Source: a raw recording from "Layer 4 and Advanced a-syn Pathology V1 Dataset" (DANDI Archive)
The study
Alpha-synuclein preformed fibrils, which seed Lewy-like aggregates, were injected into mouse primary visual cortex (V1), and neuronal calcium was imaged there in vivo months later: in layer 4 (Scnn1a-Cre:GCaMP8s mice) and at an advanced stage (Thy1-jRGECO1a mice, 11-13 months).

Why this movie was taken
It is one of many runs collected to follow V1 activity. It shows live Thy1-jRGECO1a mouse 1222, 12 months after injection; whether it got fibrils or was a control is not stated. The run is labelled DG, read as drifting gratings; stimulus times are not stored. jRGECO1a is a red calcium indicator in excitatory neurons; it brightens when they fire and does not label aggregates. Left: fluorescence, fixed contrast. Right: same field, dF/F over each pixel's 30th percentile in this clip, black 0% to white +57%; fine speckle is noise, embossed edges are tissue motion. The clip covers 59.6 s (raw frames 48-647 of 1500, at 10 Hz), four averaged per frame, about 0.4 s apart, with smoothing that blurs fast events. Frames were rigidly aligned; bleaching was not corrected. Scale not recorded; the view may be rotated or mirrored. The clip was not chosen for its content and may be uneventful.

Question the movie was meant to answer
Does calcium fluorescence change in this V1 field during the run, and if so where, when and in how much of the field?

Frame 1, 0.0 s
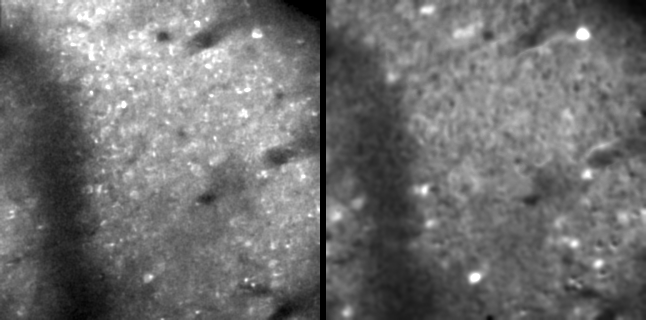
Excitatory neurons of mouse V1 fill this field, and their jRGECO1a brightens when spikes open voltage-gated calcium channels and calcium enters the cell. Small bright bodies are somata or other strongly labelled structures; the haze between them is neuropil, the pooled signal of dendrites, axons and out-of-focus cells. Blood vessels carry no indicator and absorb light, so the broad dark band is probably a large surface vessel shadowing the tissue beneath, and the smaller dark patches are probably vessels too.

In healthy V1, drifting gratings drive sparse subsets of neurons tuned to orientation and direction, while arousal and locomotion shift the whole network. Chronic alpha-synuclein seeding could disturb this balance: nine months after striatal fibril injection, mouse somatosensory cortex was more active and more synchronous, with fewer inhibitory neurons (PMC8643497). This animal's treatment is unstated and the indicator cannot show aggregates.

At the start, activity is sparse: roughly a dozen compact spots, probably somata, stand well above their own baseline, the strongest near the upper vessel and in the lower field, while most labelled cells do not stand out. The neuropil is also raised by about 30% across all the tissue, including the labelled tissue shadowed by the large vessel, which looks darker only because dim pixels are damped in the dF/F. That could be shared network activity, or partly indicator not yet bleached; later frames should separate them. The ridges along vessels reflect tissue motion.

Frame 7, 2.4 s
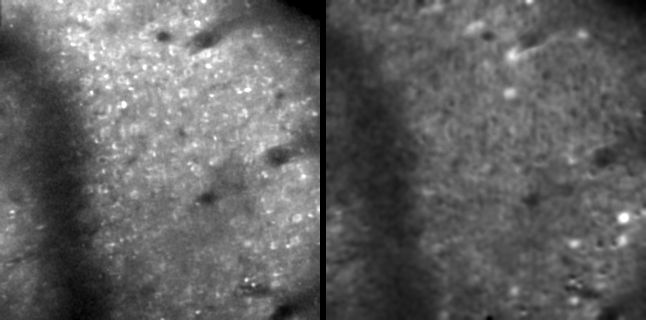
The initially active neurons are going quiet while a different few take over, so activity stays sparse but changes membership within about two seconds. The strong spots near the upper vessel and in the lower field hold for about 0.4 s and largely fade by 1.2 s; the one beside the large vessel lasts slightly longer. Such decays fit spiking slowing or stopping, with calcium then being pumped out and buffered and jRGECO1a releasing it.

Meanwhile, a cell near the right margin turns on strongly by 1.6 s and stays bright, while a neighbour peaks around 1.6-2.0 s and then declines. A small spot in the upper tissue appears by 2.4 s; the glow beside the upper vessel is less certain, because it lies on a motion ridge.

The neuropil dims gradually across much of the field, probably as shared input subsides, although bleaching, focus or blood-volume changes could contribute. Without stimulus times, this turnover cannot be assigned to a grating.

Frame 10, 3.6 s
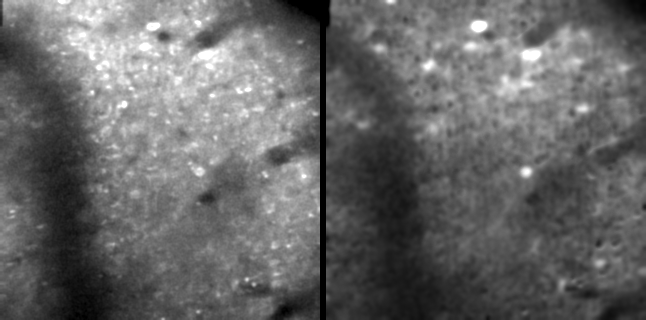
The network shifts from scattered, one-at-a-time firing to a more synchronous burst concentrated in the upper field. A neuron beside the small upper vessel leads, faintly raised at 2.4 s, strong by 2.8 s and still very bright at 3.6 s, probably through sustained or repeated spiking. The cell near the right margin meanwhile fades, largely gone by 3.2 s. Between 3.2 and 3.6 s, roughly eight more compact spots rise almost together, including a close pair under the larger upper vessel and a cell near the central vessel.

The surrounding upper neuropil brightens too, while the lower field changes little, suggesting input shared by a local population. This rebound cannot be bleaching, though it does not rule bleaching out of the earlier decline.

New ridges along the vessels at 3.2 s show that the tissue moved just before. Movement-linked arousal could drive the burst, as could a grating; a focus shift may add to it, but poorly explains compact spots intensifying after the main shift.

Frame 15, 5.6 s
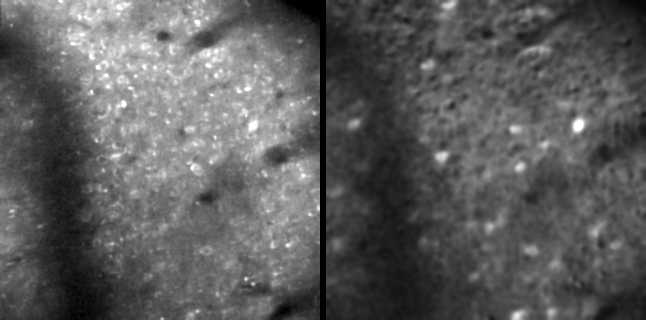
The upper-field burst breaks up, and activity passes to neurons deeper in the field. The neuron that led beside the small upper vessel weakens from 4.0 s and is gone by 4.8 s, and the pair under the larger vessel fades over the same time. Two cells nearer the large dark vessel peak later, around 4.0-4.4 s; one stays bright until 5.2 s, so the burst ends cell by cell, probably as each stops spiking and clears its calcium. A neuron above the right-hand vessel then switches on by 4.8 s and is the strongest at 5.6 s, while weaker spots appear in the central and lower field.

Upper neuropil falls with the burst, consistent with shared input waning. The tissue also shifts around 4.4-5.2 s: many somata sharpen into rings, as when focus improves around indicator-poor nuclei, and bodies that stay bright without firing regain about a tenth of their contrast. Defocus at the height of the burst may therefore have blurred some somata into the neuropil, and a few of the faint new spots may be cells coming back into focus. The strong, isolated transients remain convincing as firing.

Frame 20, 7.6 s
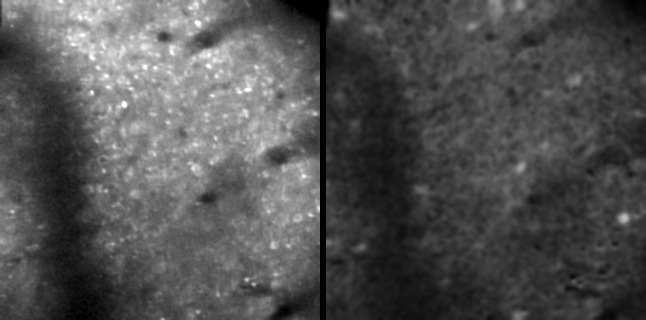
The active population empties out: neurons stop firing one after another and few replace them, so by 7.6 s the field is close to its quiet baseline. The strong neuron above the right-hand vessel drops sharply by 6.4 s, then lingers faintly to 7.2 s, as expected when spiking stops and calcium clears. A neighbour peaks around 6.0 s, and an isolated upper-field neuron brightens to a peak at 6.4 s, then largely fades by 7.2 s. The cell across the large vessel holds until 6.8 s. The main newcomer, near the right margin, emerges at 6.8 s and remains bright at 7.6 s.

Neuropil dims too, probably because shared input wanes. However, the embossed texture softens and ring-like somata become less distinct by 7.6 s, so a focus shift probably helped remove the fainter spots. It cannot easily explain strong cells peaking at different times, or one rising while its neighbours fall.

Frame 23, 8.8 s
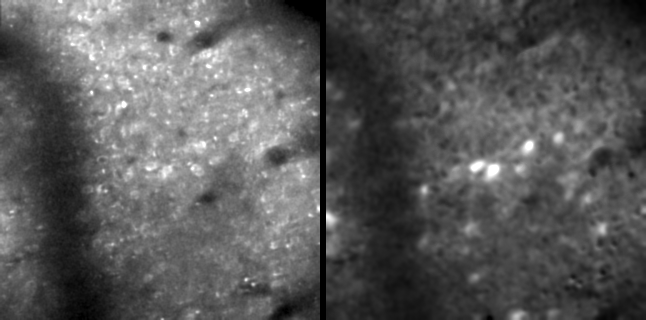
A new group of neurons fires almost together in the middle of the field, ending the lull. At 8.0 s the tissue is near its quietest and the right-margin cell has faded sharply. By 8.4 s a short row of cells rises faintly, and by 8.8 s four stand out; two close neighbours exceed +57% and visibly brighten in raw fluorescence too. A steep rise over 0.4-0.8 s suggests bursts of spikes loading the somata with calcium.

Weaker spots join in the lower field and across the large vessel, while a cell at that vessel's edge is already up by 8.4 s. Mid-field neuropil brightens around the row, so these cells probably share excitatory input. Mouse V1 neurons with different tuning are usually intermixed, so the clustering may reflect shared retinotopic drive, local coupling or chance.

Renewed vessel-edge ridges and ring-like somata indicate a tissue shift, perhaps with movement or arousal. A focus change could add faint spots, but poorly explains a few cells far outshining their neighbours.

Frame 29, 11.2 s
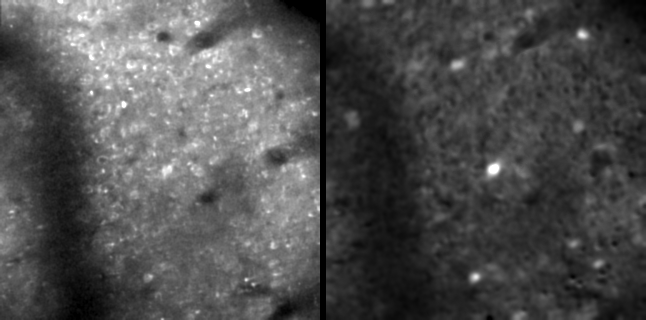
The mid-field burst recruits more neurons, then collapses until one cell dominates. By 9.2 s the row has gained a strong fifth member near the right-hand vessel, at the position of the neuron that fired at 4.8-6.0 s; separate pairs have joined in the upper field and across the large vessel. Recruitment toward the right-hand vessel could be a spreading wave, but staggered responses to shared input are equally plausible with so few cells.

Most of the row fades between 9.2 and 10.0 s, fast enough to suggest that spiking stopped abruptly. The cell at the vessel end declines more slowly, and another just below the original pair appears at 9.6 s and lasts to about 10.4 s. One of that pair weakens, then brightens again at 10.8 s and stays strong at 11.2 s, probably from a second round of spiking, although an overlapping neighbour could contribute.

By 10.8 s the two neurons that were strongest at 0.0 s, one near the upper vessel and one in the lower field, fire together again, with another upper-field cell. Such distant partners returning together suggest common input reaching the same cells, though one repeat could be chance. Neuropil meanwhile dims, so this later firing is sparse rather than network-wide. The bright crescent at the vessel edge is probably motion.

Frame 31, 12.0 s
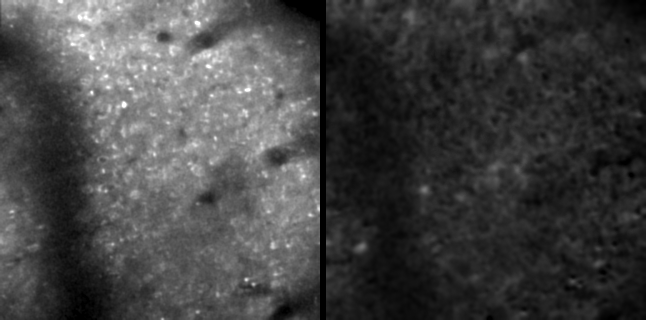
The network drops back into quiet, and this time the active neurons switch off nearly together rather than one by one. The dominant mid-field neuron, above +57% at 11.2 s, falls sharply by 11.6 s and no longer stands out at 12.0 s, and its soma also dims in raw fluorescence. The upper-field pair and the lower-field cell fade over the same 0.8 s. A drop this fast fits spiking that has stopped, leaving calcium extrusion and indicator unbinding to set the decay.

Neuropil dims across most of the field too, so the neurons have probably lost shared excitatory drive or come under broad inhibition. The soft glow left around the mid-field row may be residual local activity. Vessel edges change slightly, so a focus shift could contribute to the general dimming.

Only a few cells replace them: one weak spot beside the large vessel and another across it by 12.0 s, both too faint to call strong firing.

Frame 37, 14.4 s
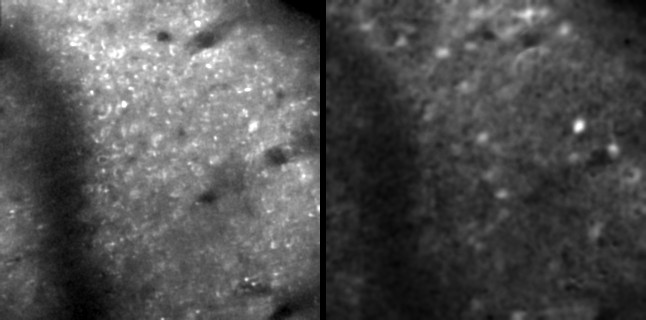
The network comes out of its lull through a relay of neurons, each firing for about a second. From 12.8 s a cell at the upper edge of the large vessel turns on, along with weaker mid-field cells and one near the lower right-hand margin; most fade by 14.0 s. A neuron beside the small upper vessel climbs gradually from 12.4 s to above +57% at 13.6 s, as expected if repeated spikes add calcium faster than it is cleared, then drops to a faint spot by 14.4 s. As it declines, a neuron above the right-hand vessel rises within 0.8 s to become the strongest, its soma also brightening in raw fluorescence. The right-hand one lies exactly where a cell fired at 4.8-6.0 and 9.2-10.8 s, so it is almost certainly the same neuron in its third bout. The upper one is not the cell that led at 3 s but its neighbour, which fired second in that burst.

Neuropil recovers from 12.8 s, mainly in the upper field, which suggests returning shared input and rules out bleaching as the whole cause of earlier dimming. At 14.4 s, crescents along the upper vessels show renewed tissue motion, so the newest faint spots there are less secure.

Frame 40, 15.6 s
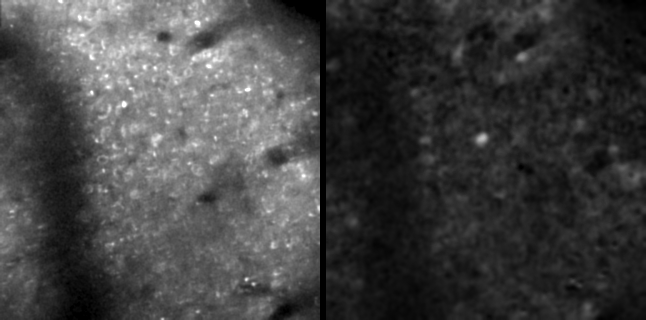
The relay passes to one last mid-field neuron, then the network falls quiet around it. The cell above the right-hand vessel holds until 14.8 s and is only faint by 15.2 s, a drop that suggests its spiking stopped abruptly. Meanwhile the mid-field neuron, already raised at 14.4 s, climbs to above +57% at 15.2 s and brightens in raw fluorescence too, probably as successive spikes add calcium. It is declining by 15.6 s but still the strongest cell. Weaker spots in the upper field, near the central vessel and in the lower right mostly fade between 14.8 and 15.6 s.

Neuropil dims late and broadly, most clearly from 15.2 to 15.6 s, as if shared drive were withdrawn. The tissue shadowed by the large vessel dims in proportion, as labelled neuropil should; bodies that stay bright without firing hold their contrast, so weaker illumination or defocus is a poor explanation. Ring-like somata also remain distinct. The bright spot on the upper vessel's edge follows a motion crescent and is not secure firing.

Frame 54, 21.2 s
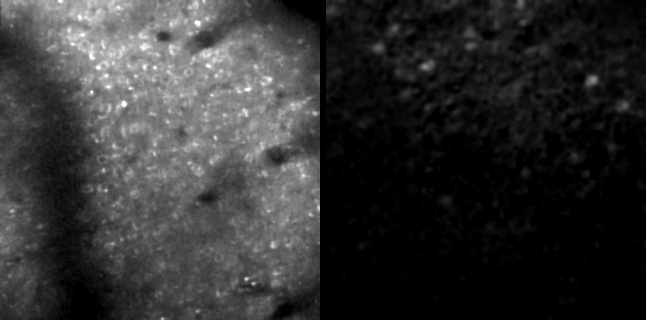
The network goes from near silence into a longer wave of activity, then quiets again. After a lull at 16.4 s, two lower-field neurons near the right margin fire one after the other, peaking at 17.2 and 17.6 s, both above +57%. By 18.4 s one is faint and the other gone, while a cell below the central vessel peaks. A mid-field neuron rises from 18.4 s to a peak at 18.8 s, joined by cells near both upper vessels and several in the lower field by 19.2 s. Neuropil stays raised throughout, so shared excitatory drive probably persists while different neurons fire in turn.

By 20.4 s most cells and neuropil have dimmed, leaving one strong cell across the large vessel. At 21.2 s a few upper-field neurons are active, one also brightening in raw fluorescence.

The lower-field neuropil then sinks slightly below its baseline while the upper stays about 5% above. Baseline here is each spot's 30th percentile rather than a silent level, so quiet neuropil can fall below it. Persistent bright bodies in the lower field do not dim, which favours a real loss of neuropil calcium there over weaker illumination, though a modest regional fall does not prove inhibition.

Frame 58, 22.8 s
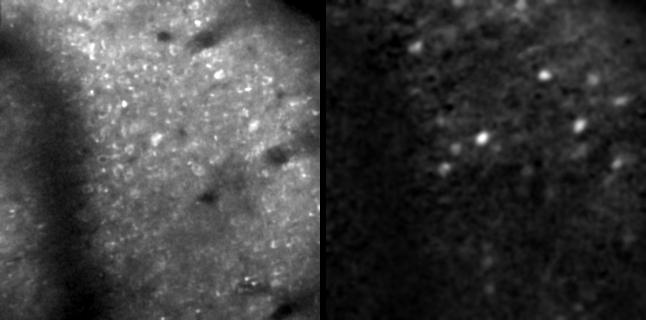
Three widely separated neurons fire almost together, breaking the quiet: one below the larger upper vessel, one in mid-field and one above the right-hand vessel. All are faintly raised at 22.0 s, at or near the top of the dF/F range by 22.4 s, and still bright at 22.8 s, with their somata brightening in raw fluorescence too. Such a steep rise and hold suggests spike bursts followed by continued firing or slow calcium clearance. The mid-field and right-hand members lie where two neurons fired one after the other at 14.4-15.2 s, so the same cells are now active together. Because distant cells rise together while most neighbours stay quiet, shared input to selected neurons is likelier than activity spreading locally; a grating onset is possible but untestable.

Weaker cells join near the right margin and mid-field, while the upper-right neuron active at 21.2 s fades.

Neuropil recovers across the field by 22.4 s, including the tissue shadowed by the large vessel, as expected if the shared input returns broadly. Bodies that stay bright without firing do not brighten with it, which argues against an illumination change.

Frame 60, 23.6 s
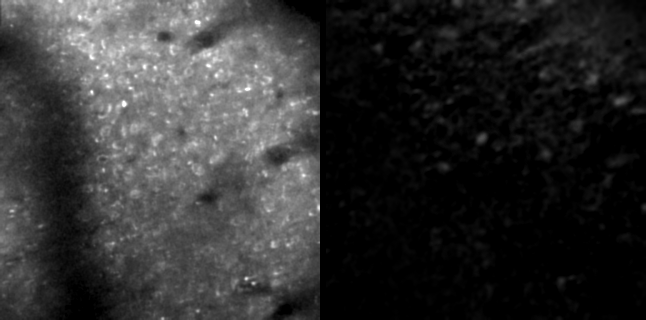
The three neurons that fired together now switch off together, and the network returns to quiet. The cell above the right-hand vessel falls most steeply, already weak by 23.2 s. The one below the larger upper vessel follows, and the mid-field cell stays strongest, though all three are faint by 23.6 s and their somata no longer stand out in raw fluorescence. In other Thy1-jRGECO1a mice the signal halves about 0.11-0.18 s after the last response peak (PMC6181368), so the 0.8 s these cells stayed bright implies continued spiking rather than slow clearance. The shared ending, like the shared start, suggests common input that came and went, with each cell stopping at a slightly different time.

A right-margin cell outlasts its neighbours, holding through 23.2 s before dimming, and only one faint newcomer appears near the right-hand vessel.

Neuropil sinks too, in the shadowed tissue as elsewhere. Bodies that stay bright without firing change little, so the dimming probably reflects the same withdrawal of input, although small tissue shifts continue.

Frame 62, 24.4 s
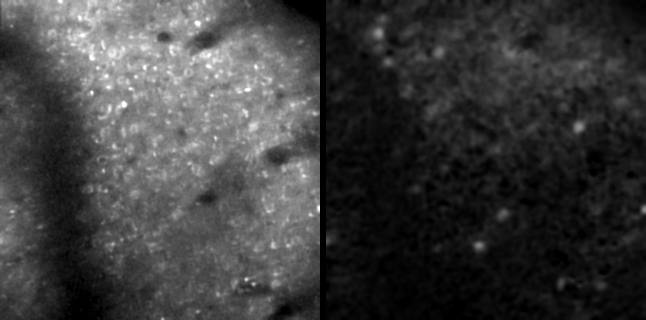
The network stirs again, with a handful of scattered neurons switching on as the last of the previous trio goes quiet. The mid-field cell fades into the background by 24.4 s. The neuron above the right-hand vessel, only faint at 23.6 s, climbs through 24.0 s to stand out at 24.4 s and brightens in raw fluorescence too. It is probably the trio's member there, firing a second time without its former partners, so that grouping looks temporary. Below the central vessel one neuron rises by 24.0 s and a neighbour follows, while a cell at the right margin also brightens. Spots near the upper end of the large vessel appear as well, though their position by its edge makes them less secure.

Neuropil recovers most in the upper field, consistent with returning shared input. The embossed texture smooths out as it does and the tissue moves a little, so a shift probably contributes to the diffuse rise; it poorly explains isolated cells brightening in sequence.

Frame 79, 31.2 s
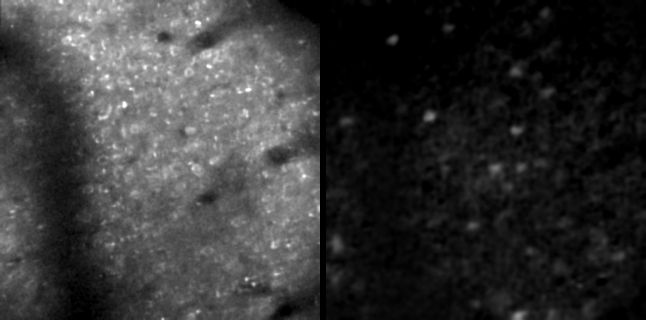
The network relays activity through successive small groups, moving between the upper field, the large vessel's edge and mid-field. An upper-field neuron is bright at 24.8-25.2 s, and by 25.6 s a cell at the upper end of the large vessel takes over, strongest of all until 26.4 s, above a faint mid-field row. By 26.8 s its neighbours and a few lower-field cells join. The upper-field neuron returns at 27.6-28.4 s, then two cells beside the small upper vessel follow in turn: the one that led the 3 s burst peaks at 28.4 s, its neighbour at 29.2 s. A neuron bordering the large vessel peaks at 30.0 s and is gone by 30.8 s, suggesting a brief spike burst. At 30.4-30.8 s a mid-field neuron and one at the upper end of the large vessel both exceed +57%; the mid-field one lies where a cell dominated at 11.2 s and is still raised at 31.2 s, so repeated participation is likely.

Neuropil follows these regional shifts, being low below the active upper field at 28.0 s, higher across most tissue at 30.0 s, then low in the upper field. Persistent bright bodies lose about a tenth of their contrast at 28.8-29.6 s, so focus shifts then, but they are steady at 28.0 and 31.2 s, when the regional differences probably reflect input moving between populations.

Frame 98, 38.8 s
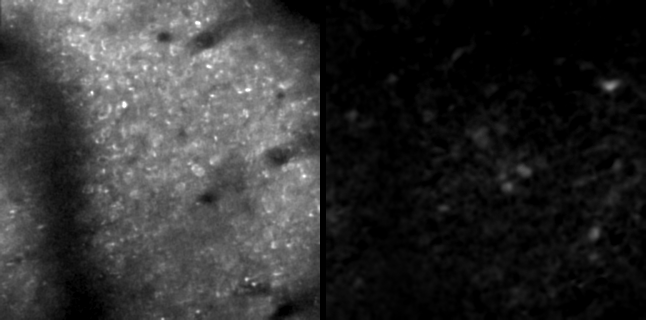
The network twice falls almost silent and twice fires again, the second burst recruiting more neurons. By 32.4 s most cells have faded, apart from one that persists at the upper end of the large vessel and a few in the upper field; by 33.6 s almost none stand out. Mid-field activity restarts at 34.4 s, and at 34.8-35.2 s a mid-field pair and an upper-field neuron are strongly active, the latter clearly brighter in raw fluorescence too. After quiet at 36.4 s, a neuron above the mid-field row and one at the upper end of the large vessel fire first, by 36.8 s, the former exceeding +57% at 37.2 s. The row itself and a cluster near the lower right margin then take over, one row member peaking at 38.0 s; by 38.8 s only residual glows remain.

Mid-field neurons recur with changing partners, as if a locally excitable group receives repeated shared drive without a fixed sequence; one of the 35.2 s pair is the cell that led at 11.2 and 30.8 s. Neuropil rises with both bursts, fitting synchronized input, perhaps from gratings or arousal. Persistent bright bodies do not swing with it, so illumination is unlikely to drive these rises. The flattened spot beside the small upper-right vessel at 38.8 s may be motion.

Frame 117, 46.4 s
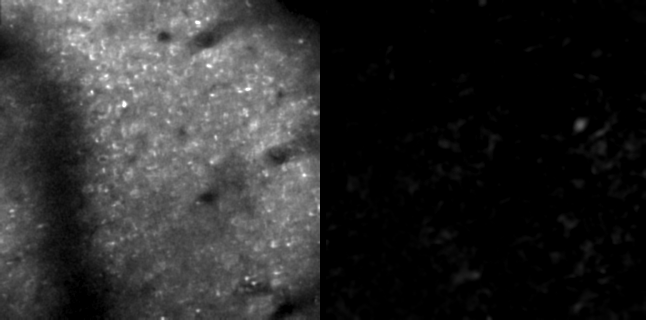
A neuron beside the small upper vessel fires at least twice, about 3 s apart, while the network around it rises and then falls almost silent. From weak upper-field activity at 40.0 s, it is very bright by 40.8-41.2 s, absent at 42.4 s and back at 44.0 s. Both times its soma appears in raw fluorescence as a ring, as expected when the indicator is kept out of the nucleus, so separate spike bursts are likely; its position is that of the cell that led at 3 and 28.4 s. Its partners differ: first cells near the large vessel and in the lower right, one of which becomes the strongest in the field at 41.6 s, then a few upper-field cells.

Neuropil is broadly raised at 41.2 s, fitting shared drive. At 45.2 s all of it lies below baseline and no soma stands out, while persistent bright bodies keep their contrast; quiet neuropil, on top of slow bleaching, explains this better than lost illumination or focus. By 46.4 s only the cell above the right-hand vessel clearly stands out.

At 44.0 s neuropil is raised only in the upper field, mostly toward the upper right, grading off over about a third of the field for roughly a second. Without matching brightening of the persistent bodies there, a local population receiving input is likelier than an illumination change, though axial motion cannot be excluded.

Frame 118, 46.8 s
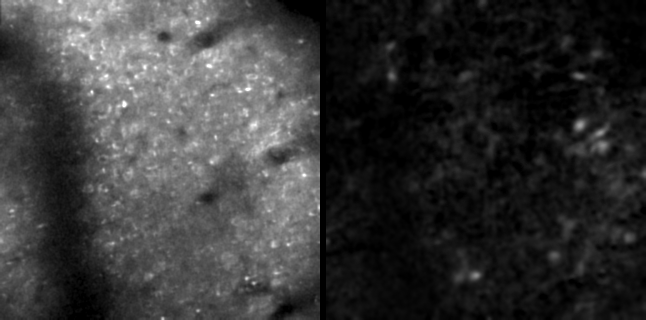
The network begins to climb out of its silence as scattered neurons join the one that was already active. The cell above the right-hand vessel brightens further, though it stays below the top of the dF/F range, so it is probably still spiking and adding calcium faster than it clears. Compact spots also appear in the lower field, two of them toward the lower right, and near the upper end of the large vessel; in the upper right a flattened spot matches a ring-like soma brightening in raw fluorescence. The strongest lower-field spot grows beside a faint glow present at 46.4 s and lies where a neuron fired at 0.0, 11.2 and 34.8 s. These distant cells rise within about 0.4 s, which suits returning shared input better than local spread.

Two bright patches nearer the right-hand vessel are less secure: one is drawn out into a streak and the other lies at the vessel's edge, so motion may contribute. Neuropil lifts by about 6% across all the tissue, most in the lower and right-hand field. Bodies that stay bright without firing do not brighten, which favours shared input over illumination, although returning embossed texture shows some motion.

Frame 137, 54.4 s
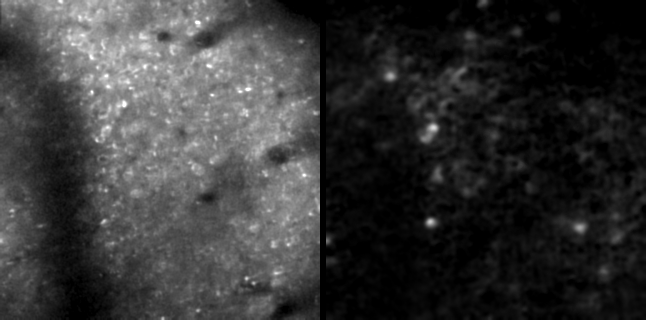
The recovery that began at 46.8 s does not last: the network fires in brief, sparse episodes, falls almost silent, then reactivates along the large vessel. The cell above the right-hand vessel is off by 48.0 s, leaving a few weak, scattered spots. At 49.2 s a pair just above the central vessel fires, the stronger brightening in raw fluorescence too, but it is gone by 50.4 s, consistent with a short spike burst. A lone lower-right cell follows at 50.4-51.2 s and a few upper-field cells at 52.0-52.4 s, the strongest a flattened soma in the upper right whose ring brightens in raw fluorescence.

At 53.2 s all neuropil lies about 10% below baseline and no active group stands out. The persistent bright bodies are much less affected, so withdrawn network activity on top of slow bleaching explains the fall better than lost illumination. The rebound rules out bleaching alone.

By 54.4 s a close pair and a lower neuron bordering the large vessel are strong, with matching raw brightening, and another cell fires toward the lower right. The spot at the vessel's upper end reappears where it was at 46.8 s and where it was strongest of all at 25.6-26.4 s, so it is very probably a real neuron. Neuropil rises most near the pair, suggesting shared local input.

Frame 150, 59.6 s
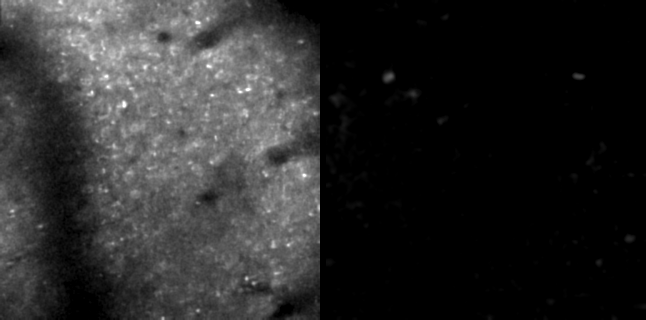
The network discharges once more, falls into its longest lull, then briefly reactivates before the clip ends. By 55.2 s the upper member of the close pair has faded while the lower one lingers. Firing passes to a soma above them, beside a body that is always bright, which itself brightens in raw fluorescence, to a pair beside the small upper vessel and to two weaker mid-field cells. Most fade by 56.0 s.

From 56.8 to 58.0 s all neuropil stays below baseline and almost no soma exceeds it. Persistent bright bodies hold their level through this lull, so it is probably real quiet on top of slow bleaching, not lost light.

Several separated cells are active at 58.8 s. One reappears where the upper pair member was, suggesting repeated participation; another returns at the large vessel's upper end and lasts to 59.6 s, strengthening the case for a neuron. A lower-right cell weakens. The flattened upper-right spot is a neuron too: its ring-like soma brightens in raw fluorescence, in the place where it did at 32.0, 46.8 and 52.4 s.

Across the clip, calcium changes recur in sparse, shifting groups, and neuropil rises and falls with the number of active somata. Focus shifts and bleaching distort these swings but do not explain most of them; neither grating responses nor alpha-synuclein effects can be identified here.

